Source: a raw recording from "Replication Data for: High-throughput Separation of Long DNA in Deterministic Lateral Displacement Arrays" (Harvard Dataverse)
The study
The authors drive stained, purified DNA by pressure through PDMS micropillar arrays (pitch about 18 µm, gaps 2.8 µm, row shift 1/50) and ask how DNA length, concentration and flow speed affect sideways displacement. There are no cells or enzymes; motion is passive.

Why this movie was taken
It is one of a series combining three lambda DNA concentrations with several pressures, at inlet and outlet, to compare lateral distributions. Here phage lambda DNA (48.5 kbp, 230 µg/mL, the highest concentration) is mixed with a 0.25-10 kbp ladder (100 µg/mL) at 10 mbar (mean gap speed about 140 µm/s). The sample enters along one side, beside DNA-free buffer. This is the outlet region; flow is inferred right to left. Two unregistered panels show the same region simultaneously: left lambda (YOYO-1), right ladder (YOYO-3); assignment is inferred and bleed-through uncorrected. Pillars are unstained. Widefield 10x, 1.6 µm/pixel; 220 consecutive frames 51.7 ms apart (50 ms exposure), 24.27-35.60 s of a 60 s recording. Flow start time is unknown. Light smoothing, fixed contrast per panel, gamma 0.7; panel brightness is not comparable.

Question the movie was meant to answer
How are the long and short DNA distributed across the array width at the outlet under these conditions, and are the distributions steady over time?

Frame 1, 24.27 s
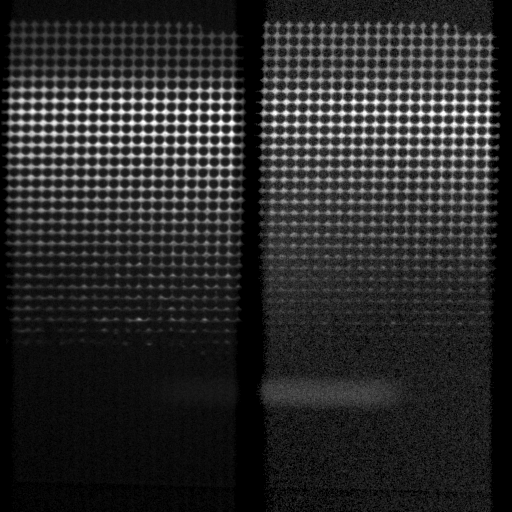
Lambda DNA and a ladder of much shorter fragments are being pushed together through a forest of pillars that sorts polymers by effective size. Each coil is soft: flow through the gaps can stretch it, and thermal motion pulls it back. In deterministic displacement generally, small objects follow the streamlines weaving between pillars, while objects above a critical size are bumped sideways at each row. By the usual rigid-sphere estimate that size is about 0.6 µm here, so lambda coils (over 1 µm across) should bump and most of the ladder should not. At 230 µg/mL, however, lambda coils should overlap: reported overlap concentrations are near 50 µg/mL (PMC6465312) and 100 µg/mL (PMC10893274). Entanglement may be only weak, but crowding may still change how both populations move.

At the outlet, both populations span much of the array and largely overlap, with their strongest signal in similar lanes, although bleed-through could exaggerate the match. Lambda rises abruptly from a few dim lanes along one edge, then declines gradually to an uneven far margin of bright spots and short streaks, probably single molecules or small clusters. The ladder fades more smoothly, as unresolved short fragments would. Beyond lies apparently DNA-free buffer; the diffuse patch there lacks pillar structure and is probably optical. Steadiness cannot be judged yet.

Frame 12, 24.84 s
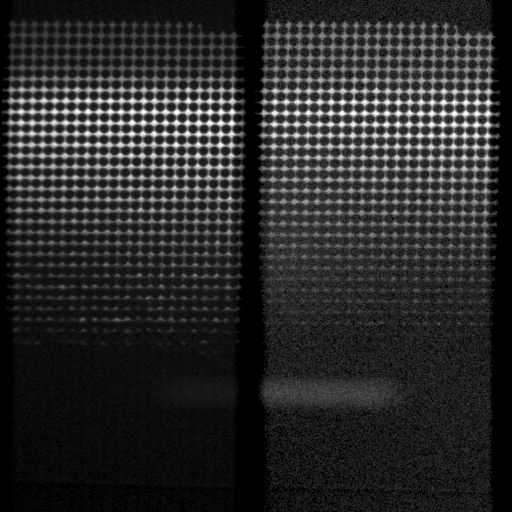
Lambda DNA is being carried steadily through the outlet, and the interval supports the inferred flow direction. In the sparse outer margin, a bright lambda streak, either one molecule or a small cluster, travels about 30 µm right to left along its lane, passing fewer than two pillars at roughly 50 µm/s; another bright spot a few lanes inward moves at a similar pace. That is slower than the 140 µm/s mean gap speed, as expected where fluid slows in the wider spaces between gaps; drag near pillar walls could add to it. The streak also spreads and dims, perhaps because the coil stretches or a cluster loosens.

Neither feature changes lane, but a full bump over this distance would shift it by under 1 µm, so this cannot separate bumping from following streamlines. Both populations keep their lateral profiles, including lambda's abrupt edge. Continuous replacement of molecules therefore sustains a pattern that is steady over half a second, with longer stability untested.

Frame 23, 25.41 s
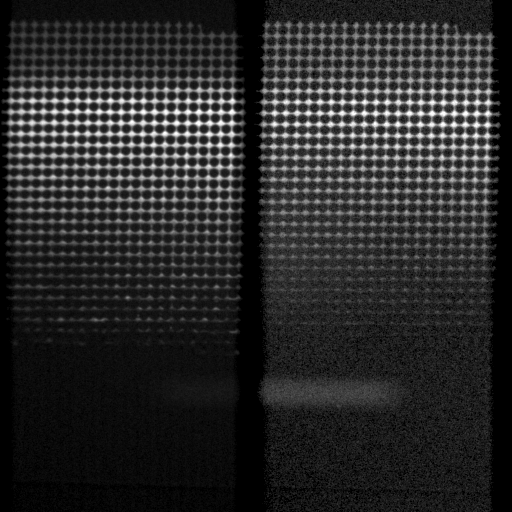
Single lambda molecules, or small clusters, are being cyclically stretched and released as they pass the pillars. In the sparse margin, the bright streak followed earlier and the compact spot two lanes inward each advance about 33 µm without changing lane, at roughly 55-60 µm/s. Both alternate between compact and drawn-out about every 0.3 s, close to the time needed to cover one 18 µm pitch. Probably the accelerating flow at each gap elongates the DNA and the slower fluid beyond lets it recoil, although motion blur during fast gap passage adds length. Because the streak recompacts, its earlier spreading was probably reversible deformation rather than a cluster loosening.

New bright lambda features enter from upstream in the outermost lanes, so supply there is patchy, as expected when few molecules pass. In the ladder panel, bright lambda carriers leave only faint companions, roughly a quarter as strong, as bleed-through would. One small moving spot in the streak's lane differs: its ladder signal is nearly three times what that share predicts. Ladder DNA or its dye probably travels with it. Both broad profiles, including lambda's sharp edge, have now held for about 1.1 s.

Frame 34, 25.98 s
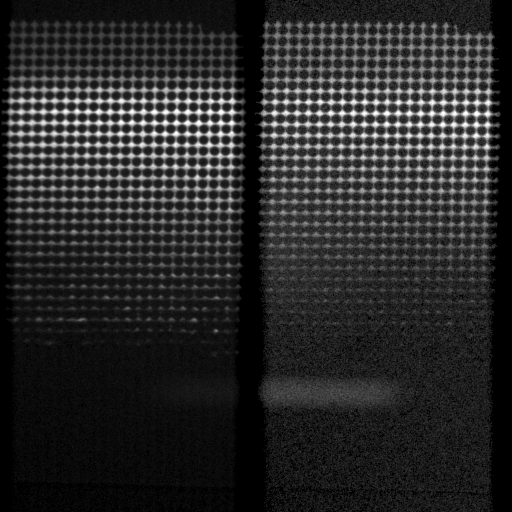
Lambda DNA's stretch-and-release cycle looks like a response to each molecule's own position among the pillars, not to a pulsing pressure. The long-followed streak advances another 35 µm or so, drawing out and shortening as it goes. In the next lane outward, a feature that entered from upstream compacts and stays compact for about 0.2 s, even while the streak is elongated, so the two are out of step. The newcomer creeps while compact, then moves faster as it elongates, which fits slow fluid in the wide spaces and acceleration at the gaps, though blur still exaggerates its length.

The streak has now passed about five pillars without leaving its lane. That still fits either mode: a bumped coil keeps its lane, and a coil following the streamlines should switch lanes only about once per 50 pillars. Lambda keeps arriving sporadically in the farthest lanes, while both broad profiles remain unchanged after about 1.7 s.

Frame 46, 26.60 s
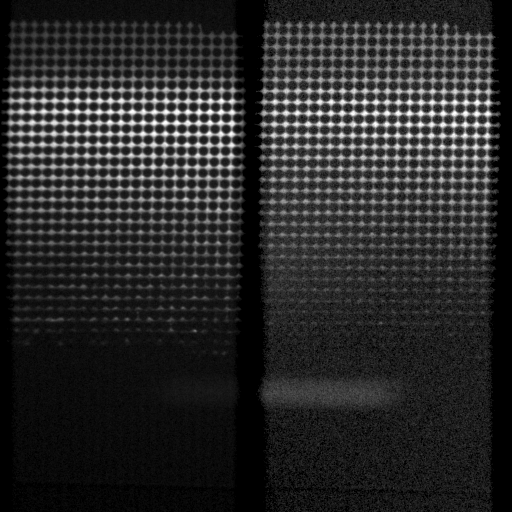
Lambda DNA's deformation now looks locked to the pillar lattice. The newcomer in the outer lane returns to a compact spot about every 0.31 s, each time one 18 µm pitch farther downstream, and is drawn out and dimmer in between. The long-followed streak, one lane inward, keeps the same rhythm at the same mean speed of roughly 58 µm/s, but is longest when the newcomer is compact. Pressure pulses should stretch both together, so this strengthens the case for local pillar geometry. In other work, stretched lambda in water-like buffer relaxes over about 0.1 s, so a coil probably has just enough time to recoil between gaps, although blur still inflates the contrast.

Farther out, a faint string of lambda spots advances about 35 µm into a previously dark stretch of its lane, so individual lanes still fill intermittently. The bulk lambda and ladder profiles remain steady after 2.3 s: fluctuations are confined to the sparse margin, where few molecules pass.

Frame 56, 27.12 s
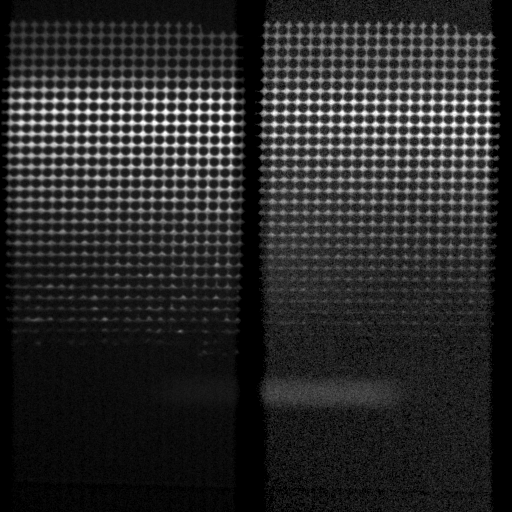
Lambda DNA in the farthest lane appears to leave it at a particular pillar, which is why the faint outermost string has not pushed its front farther downstream. Its leading signal draws out and fades beside that pillar; within about 0.15 s a short thread appears in the gap toward the next lane inward, then runs on along that lane. A coil following the streamlines would switch lanes this way.

Some discrete signal in the ladder panel is more than bleed-through. The small spot there advances about 35 µm, roughly two pillar pitches, together with a lambda spot in the corresponding lane. Its ladder signal relative to lambda is nearly three times that of the bright newcomer's faint companion. Bleed-through therefore suits the companion, but this carrier probably also holds ladder fragments, or one molecule has taken up both dyes.

The newcomer keeps its lane but covers only about 24 µm, whereas the long streak moves about 33 µm, so pace varies between molecules, pillar positions or paths. Both bulk profiles remain steady after about 2.9 s.

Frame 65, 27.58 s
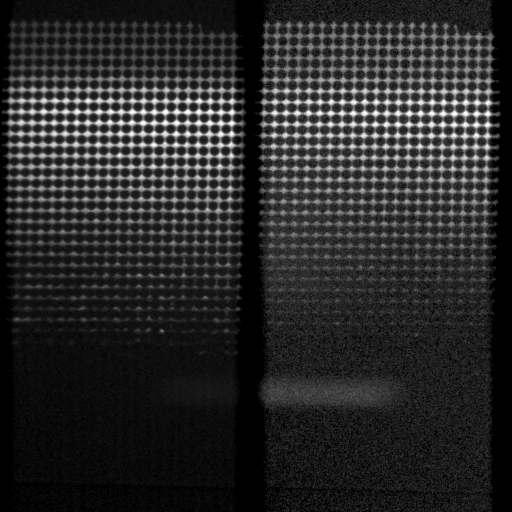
Lambda DNA in the outer margin keeps flowing, but one trailing group appears to lag, so transport there is not uniform. The bright newcomer recovers its usual pace: it covers about 29 µm, lingering compact for roughly 0.15 s before shifting on and appearing compact again about one pitch downstream. Its shorter advance last time was therefore mostly a matter of where in the stop-and-go cycle it was sampled. The long streak keeps its lane and nears the downstream edge of view.

In the outermost lane, by contrast, the leading bright lambda spot sits within about 5 µm of its earlier position, while more DNA enters behind it. The exit there is nevertheless open: a fainter piece just ahead of it slips through the gap beside the pillar and, within about 0.2 s, lies along the near side of the next lane inward. The bright coil is therefore probably creeping along slow streamlines close to the pillar rather than caught on it.

The newcomer's faint companion in the ladder panel follows the same displacement and is compact at the same moment, which strengthens the bleed-through explanation for that pair. Both bulk profiles, with lambda's sharp inner edge, remain steady after 3.3 s.

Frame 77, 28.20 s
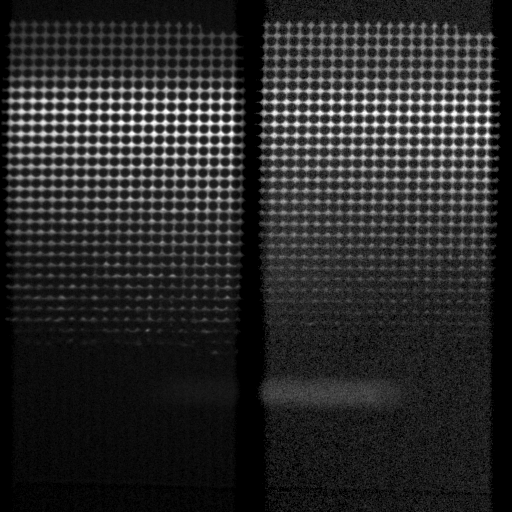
A lambda carrier in the outer margin has slowed, while the supply around it keeps turning over. The newcomer keeps its lane but advances only about 22 µm, near 36 µm/s. It creeps while compact for about 0.2 s, loses its distinct spot as it jumps ahead, then reappears compact nearly one pitch downstream and creeps again. Successive compact phases are now about 0.4 s apart, so its 0.31 s rhythm is not fixed, and my attribution of its earlier short advance mostly to sampling now looks too strong. Probably it has drifted onto slower streamlines or nearer a pillar wall.

In the farthest lane, the leading spots leave by changing lanes. Between about 27.7 and 28.0 s they draw out into a slanting thread that passes through the gap beside the pillar and joins the near side of the next lane inward, so they had been creeping, not captured. A bright follower has moved up behind them. The long streak appears to have left downstream, as expected. Through these exchanges, both bulk profiles and lambda's sharp inner edge remain steady after 3.9 s.

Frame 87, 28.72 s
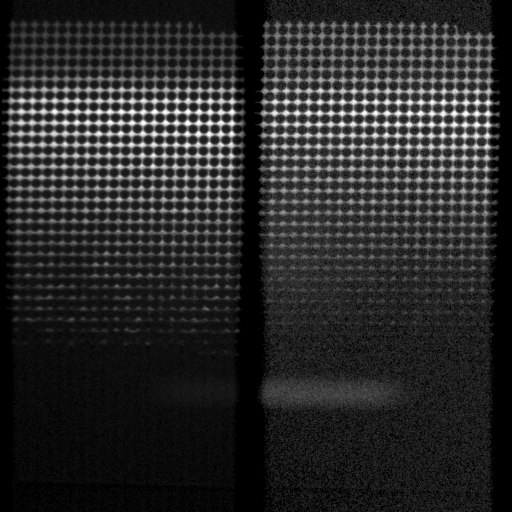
Lambda DNA goes on moving in stop-and-go steps, and the newcomer partly recovers its pace. Keeping its lane, it jumps about one pitch downstream, creeps as a compact spot for roughly 0.15 s, then draws out again, covering about 26 µm at a mean of 50 µm/s. Its slow spell was therefore temporary, fitting a changed path or brief wall drag better than lasting capture.

It ends as a curved streak about 20 µm long bending around a pillar. That is more than blur alone should give at the mean gap speed (about 7 µm per exposure), so this is better evidence for real stretching. The length is close to that of a fully extended stained lambda molecule, so either one coil is strongly extended or a small cluster has been drawn out in line.

Not all carriers go this slowly. A spot just inside the next lane from the farthest one, one that had probably just changed lanes, covers about 60 µm at roughly 115 µm/s, twice the newcomer's pace and with little pausing. Pace thus probably depends on where across its lane DNA rides: slow beside a pillar, fast in midstream. In the farthest lane, the bright follower spreads into a fainter streak with its front roughly one pitch downstream. Both bulk profiles remain steady after about 4.4 s.

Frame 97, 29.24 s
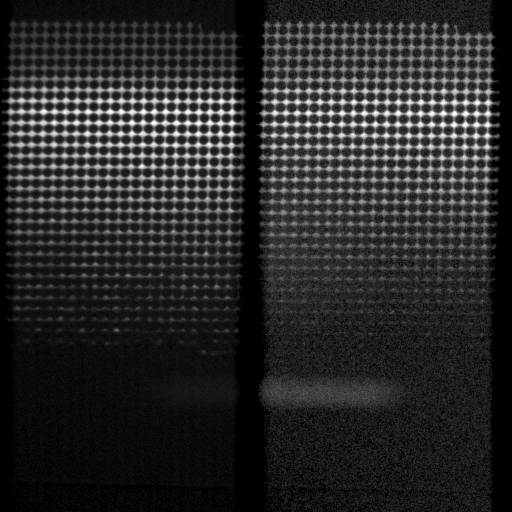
Lambda DNA's extension is reversible even when it nears full length, so the flow is reshaping the newcomer rather than pulling it apart. Its 20 µm curved streak gathers into a compact spot within about 0.1 s, holds for roughly 0.15 s, draws out again as a curved streak around the next pillar, and is compact once more about one pitch (17 µm) downstream.

By continuity, fluid narrowing from an 18 µm pitch to a 2.8 µm gap should speed up about sixfold, probably enough to draw a coil a few micrometres wide to about this length. The slowing beyond the gap should then push it back together, so recompaction need not rely on elastic recoil alone, as my earlier notes implied, and it cannot distinguish one coil from a small cluster.

In the farthest lane, the faint streak gives way to two compact spots about one pitch apart, with no clear advance of its front. Both bulk profiles remain steady after 5.0 s.

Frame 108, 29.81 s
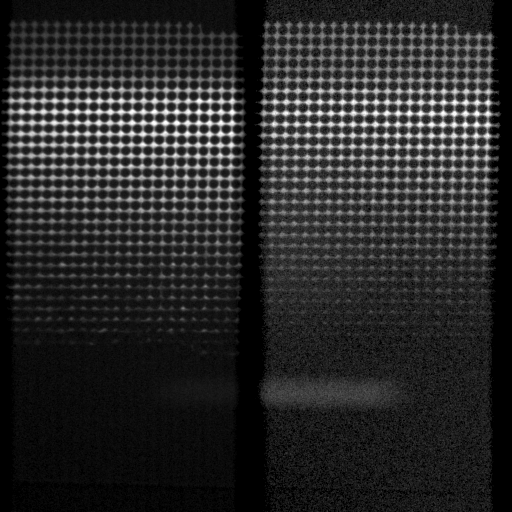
Lambda DNA moves through the lattice in two gears, and their ratio fits the fluid speeding up at each gap. The newcomer, still in its lane, creeps as a compact spot at roughly 20-30 µm/s, draws out into a streak, then advances about 11 µm in 0.1 s. It recompacts for at least 0.15 s and stretches again, about one pitch and 0.37 s after its previous stretch. The roughly four- to fivefold contrast in pace is near the sixfold expected from continuity, given the coarse sampling.

It covers about 24 µm, near 42 µm/s overall, still below its original 58 µm/s, so my calling its slow spell temporary was premature. It may be riding slower streamlines closer to a pillar wall.

In the farthest lane, the leading spot brightens at the last pillar, slides to its edge and draws out, and by the end a thin thread stands in the gap leading to the next lane inward. Its dimming there is thus stretching on the way out of the lane rather than loss of the DNA. Both bulk profiles, with lambda's sharp inner edge, remain steady after 5.5 s.

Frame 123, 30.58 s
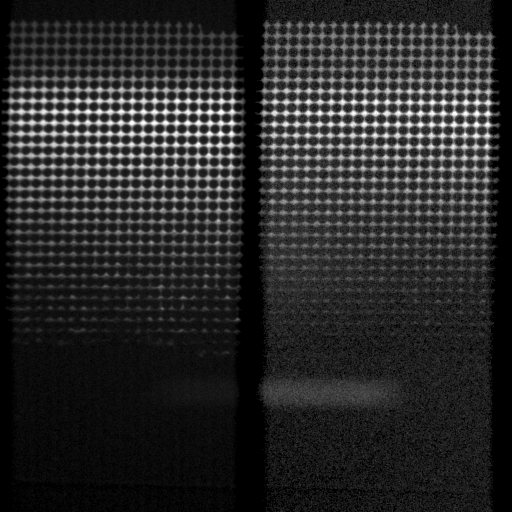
Lambda DNA now shows that the pillar rhythm is shared along a lane. The newcomer twice creeps as a compact spot at about 20 µm/s, then draws out and moves faster. Successive compact phases lie one pitch and roughly 0.36 s apart, so it averages about 50 µm/s, a partial recovery. A second bright carrier about nine pitches upstream stretches and compacts almost in step with it while the separation holds. Carriers a whole number of pitches apart should meet gaps together, so this fits local geometry without pressure pulses.

In the farthest populated lane, more lambda arrives, yet its front again stops at the same place, because DNA keeps leaving there for the next lane inward. At the start, a thread stands in the gap beside the front pillar; within about 0.15 s its signal lies along the near side of the inner lane, and it then stretches over two to three pitches. Molecules following streamlines would switch lanes this way, so at least some lambda here is not bumping at this site. Whether each thread is one molecule or several is not resolved. Both bulk profiles remain steady after 6.3 s.

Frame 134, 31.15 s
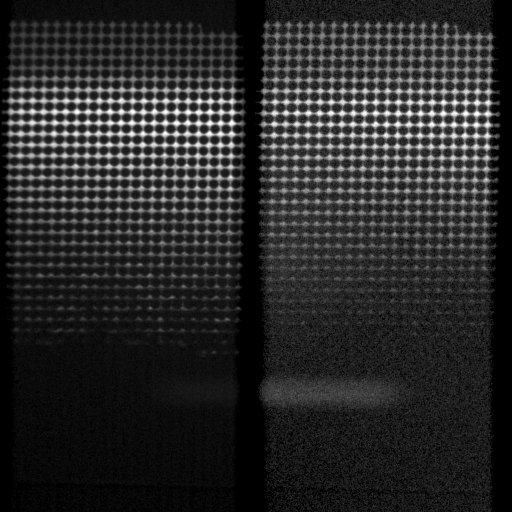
Lambda DNA in the farthest populated lane goes on switching into the next lane inward at the same pillars. Around 30.8 s signal stands in the connecting gap and then draws out along the near side of the inner lane, forming a fresh group about two pitches downstream of the front. The group already there moves on by roughly 60 µm, near 110 µm/s, about twice the newcomer's pace.

The geometry explains why the site stays fixed. The lanes lean toward the buffer side relative to the channel wall by roughly 1 in 40 to 1 in 50, so fluid running parallel to the channel must slip inward by one lane about every 40-50 pillars, and the array's opposite edge gains a lane at about the same distance along the flow. DNA that follows this fluid keeps its place across the channel but changes lanes. Faint lambda signal also bridges neighbouring lanes in the outer upstream part, but there the direction of any crossing is not resolved.

The newcomer keeps its own lane and passes two gaps about 0.3 s apart, covering about 35 µm. It is back to its original pace near 60 µm/s, so its slow spell was temporary after all. Both bulk profiles remain steady after 6.9 s.

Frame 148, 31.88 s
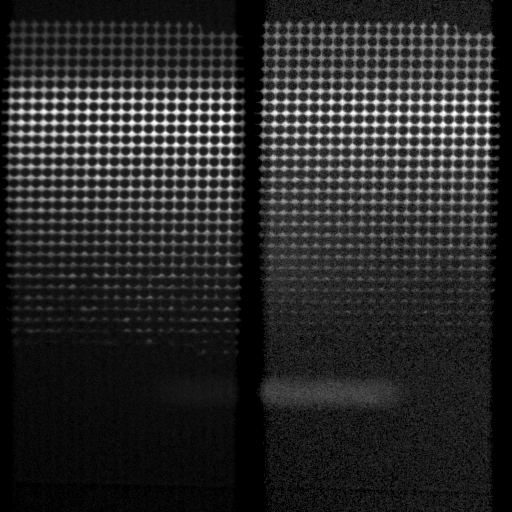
Lambda DNA in the farthest populated lane keeps being resupplied without building up, which favours a hand-off inward over capture. Its front remains at the same pillars and does not brighten lastingly, while the next lane inward carries a bright compact spot about five pitches downstream, with fainter DNA ahead. At the hand-off site a faint thread again bends through the gap into the inner lane late in the interval. Because these coils switch, they are following streamlines rather than bumping at this point, perhaps because stretching at the gaps makes them effectively smaller than their relaxed size. The fixed switching site would then mark where the outermost DNA-bearing streamline crosses between lanes.

The newcomer keeps its lane, advancing about 40 µm (55 µm/s) with a compact pause of about 0.15 s. It has now covered roughly 18 pitches, still too few to rule out the once-per-50-pillar switching of streamline-following DNA. Both bulk profiles remain steady after 7.6 s.

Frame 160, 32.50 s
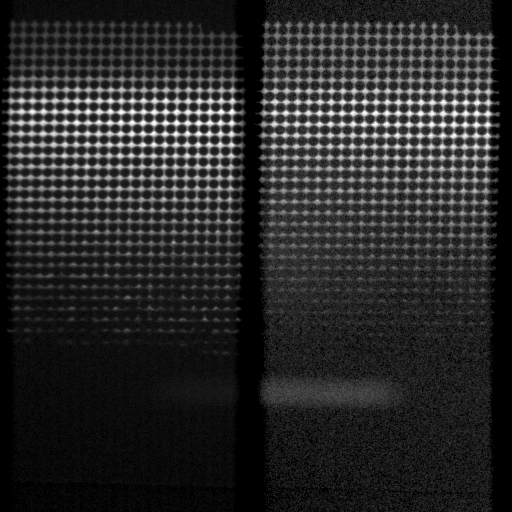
Lambda DNA rides its lanes with little mixing along them, so patchiness in the supply is carried downstream rather than erased. In the newcomer's lane, the nearly empty stretch behind it and the group that follows shift downstream together by roughly 30-35 µm. That is expected: a lambda coil diffuses about 1 µm in this time, far less than it is carried. The newcomer stays in lane, passes through another compact-faint-compact cycle about one pitch apart, and nears the downstream edge after roughly 20 pitches.

In the farthest lane, the front holds at the same pillars while DNA leaves it at least twice: near 32.0 s and again near 32.3 s, signal stands in the connecting gap and then lies along the near side of the next lane inward, up to two pitches downstream. The bright spot already there moves on by about 38 µm. Repeated crossings at one place point to a standing feature of the flow rather than a chance event.

Both bulk profiles remain steady after 8.2 s. At the margin's pace DNA crosses the view in about 7 s, and faint features in the bulk drift at a similar pace, so its molecules have probably been replaced entirely without changing the distribution.

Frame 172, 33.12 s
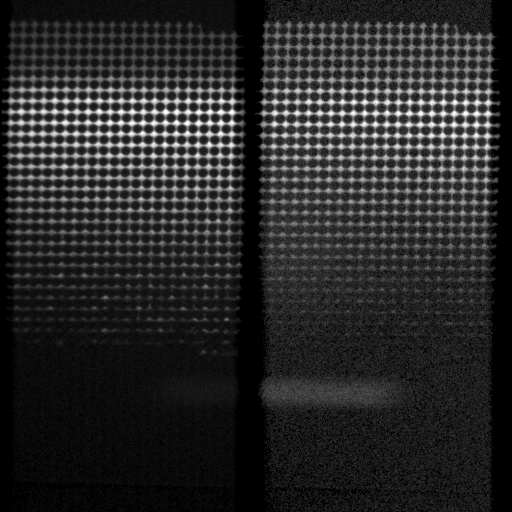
Lambda DNA is reshaped on the same pillar rhythm in separate lanes. Two bright carriers three lanes apart, at about the same distance along the flow, advance roughly 35 µm in near synchrony, at about 57 µm/s. The inner one is compact, draws out within 0.1 s, gathers one pitch downstream by 0.3 s, then repeats. The outer one follows a similar but less distinct sequence. With a 1/50 row shift, gaps three lanes apart are offset by only about 1 µm, so molecules side by side should meet them together. Synchrony alone could also suggest pulsing pressure, but the out-of-step carriers seen earlier argue against that.

The newcomer is no longer distinguishable and has probably left downstream. In the farthest lane, lambda again reaches the last pillars and brightens there, creeping. Signal beside it in the next lane inward has travelled along that lane itself from upstream, so it does not bear on the hand-off, and no clear new crossing is seen in this interval. Both bulk profiles remain steady after about 8.8 s.

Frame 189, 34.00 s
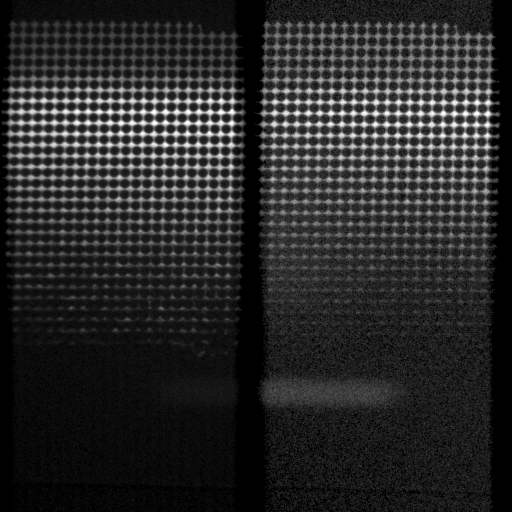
Lambda DNA is now seen changing lanes at the hand-off site. From about 33.4 s the compact spot at the last pillars of the farthest lane extends along the pillar and fades as it is drawn out; by 33.6 s signal stands in the connecting gap, and by 33.8 s it lies on the near side of the next lane inward, where it stretches to about two pitches by the end. The farthest lane itself stays dark beyond that site. This is DNA threading between pillars with the fluid and being extended as it crosses, although one molecule cannot be told from a small cluster. A second bright spot has meanwhile moved up to the last pillars.

Farther in, the inner of the two synchronous carriers stays in its lane and advances about three pitches (roughly 55 µm) at near 60 µm/s, appearing compact about once per 0.3 s, so the crossing does not reflect a general change in flow. The outer carrier is fainter and harder to identify. Both bulk profiles, including lambda's sharp inner edge, remain steady after 9.7 s.

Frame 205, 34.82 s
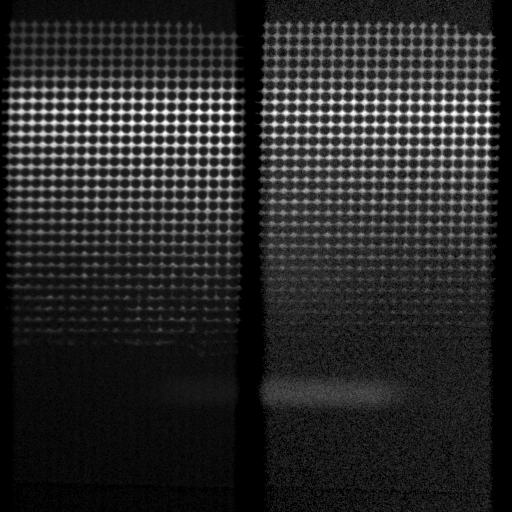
A second lambda carrier follows the first through the hand-off site, so the crossing is repeated within a second. Between about 34.05 and 34.3 s the spot at the last pillars of the farthest lane is drawn along the pillar, appears as a curved thread reaching into the gap, and joins the near side of the next lane inward. The DNA that crossed before it runs ahead: its leading part covers about 70 µm at roughly 80 µm/s, faster than the 50-60 µm/s of most margin carriers, perhaps because it has moved off the pillar wall into faster fluid. Together they span about four pitches, more than one stretched lambda molecule should cover, so several molecules are probably in line. In the farthest lane the signal fades to faint outlines around the pillars and still does not extend beyond the front, so supply dwindles without DNA piling up.

Fainter links also join neighbouring lanes a little farther in, some well downstream of that front. If these are crossings, switching is not special to the outermost lane, as expected where a small share of streamlines changes lanes at every row; coils draped around pillars could look similar.

Both bulk profiles, including lambda's sharp inner edge, remain steady after 10.5 s, so this exchange stays a detail of the margin.

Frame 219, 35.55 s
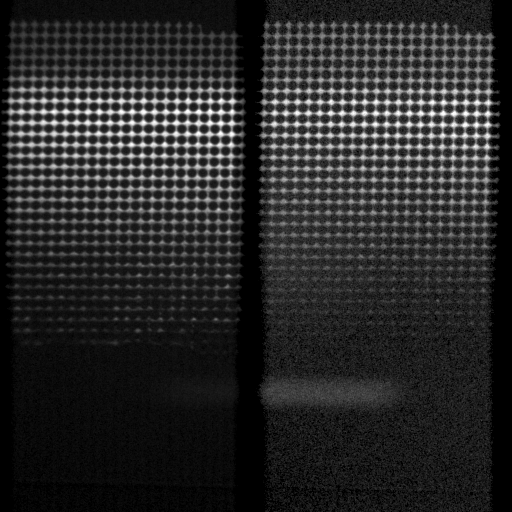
Lambda DNA leaving the hand-off site is carried on as a loose procession, which supports my reading of several molecules rather than one overstretched coil. In the lane just inward of the farthest one, the signal breaks into a bright spot and fainter segments spread over roughly eight or nine pitches. The bright spot covers about 75 µm, near 100 µm/s, closing on the DNA ahead of it, while an older group downstream advances about 50 µm, near 70 µm/s, so pace differs even within one lane. The farthest lane now holds only faint DNA and still ends at the same pillars, so the arriving supply passes without building up.

Both bulk profiles have now stayed steady for about 11.3 s. Lambda keeps a few dim lanes, an abrupt rise and a long patchy decline; the ladder fades more smoothly across largely the same lanes, so separation here looks poor. Bleed-through adds to the overlap but does not create it: judged from passing lambda carriers it is about a quarter of the lambda signal, too little to supply most of the ladder signal in the bulk. Crowding of overlapping coils is a plausible cause, but without the inlet and matched dilute runs, neither net displacement nor that cause can be tested.

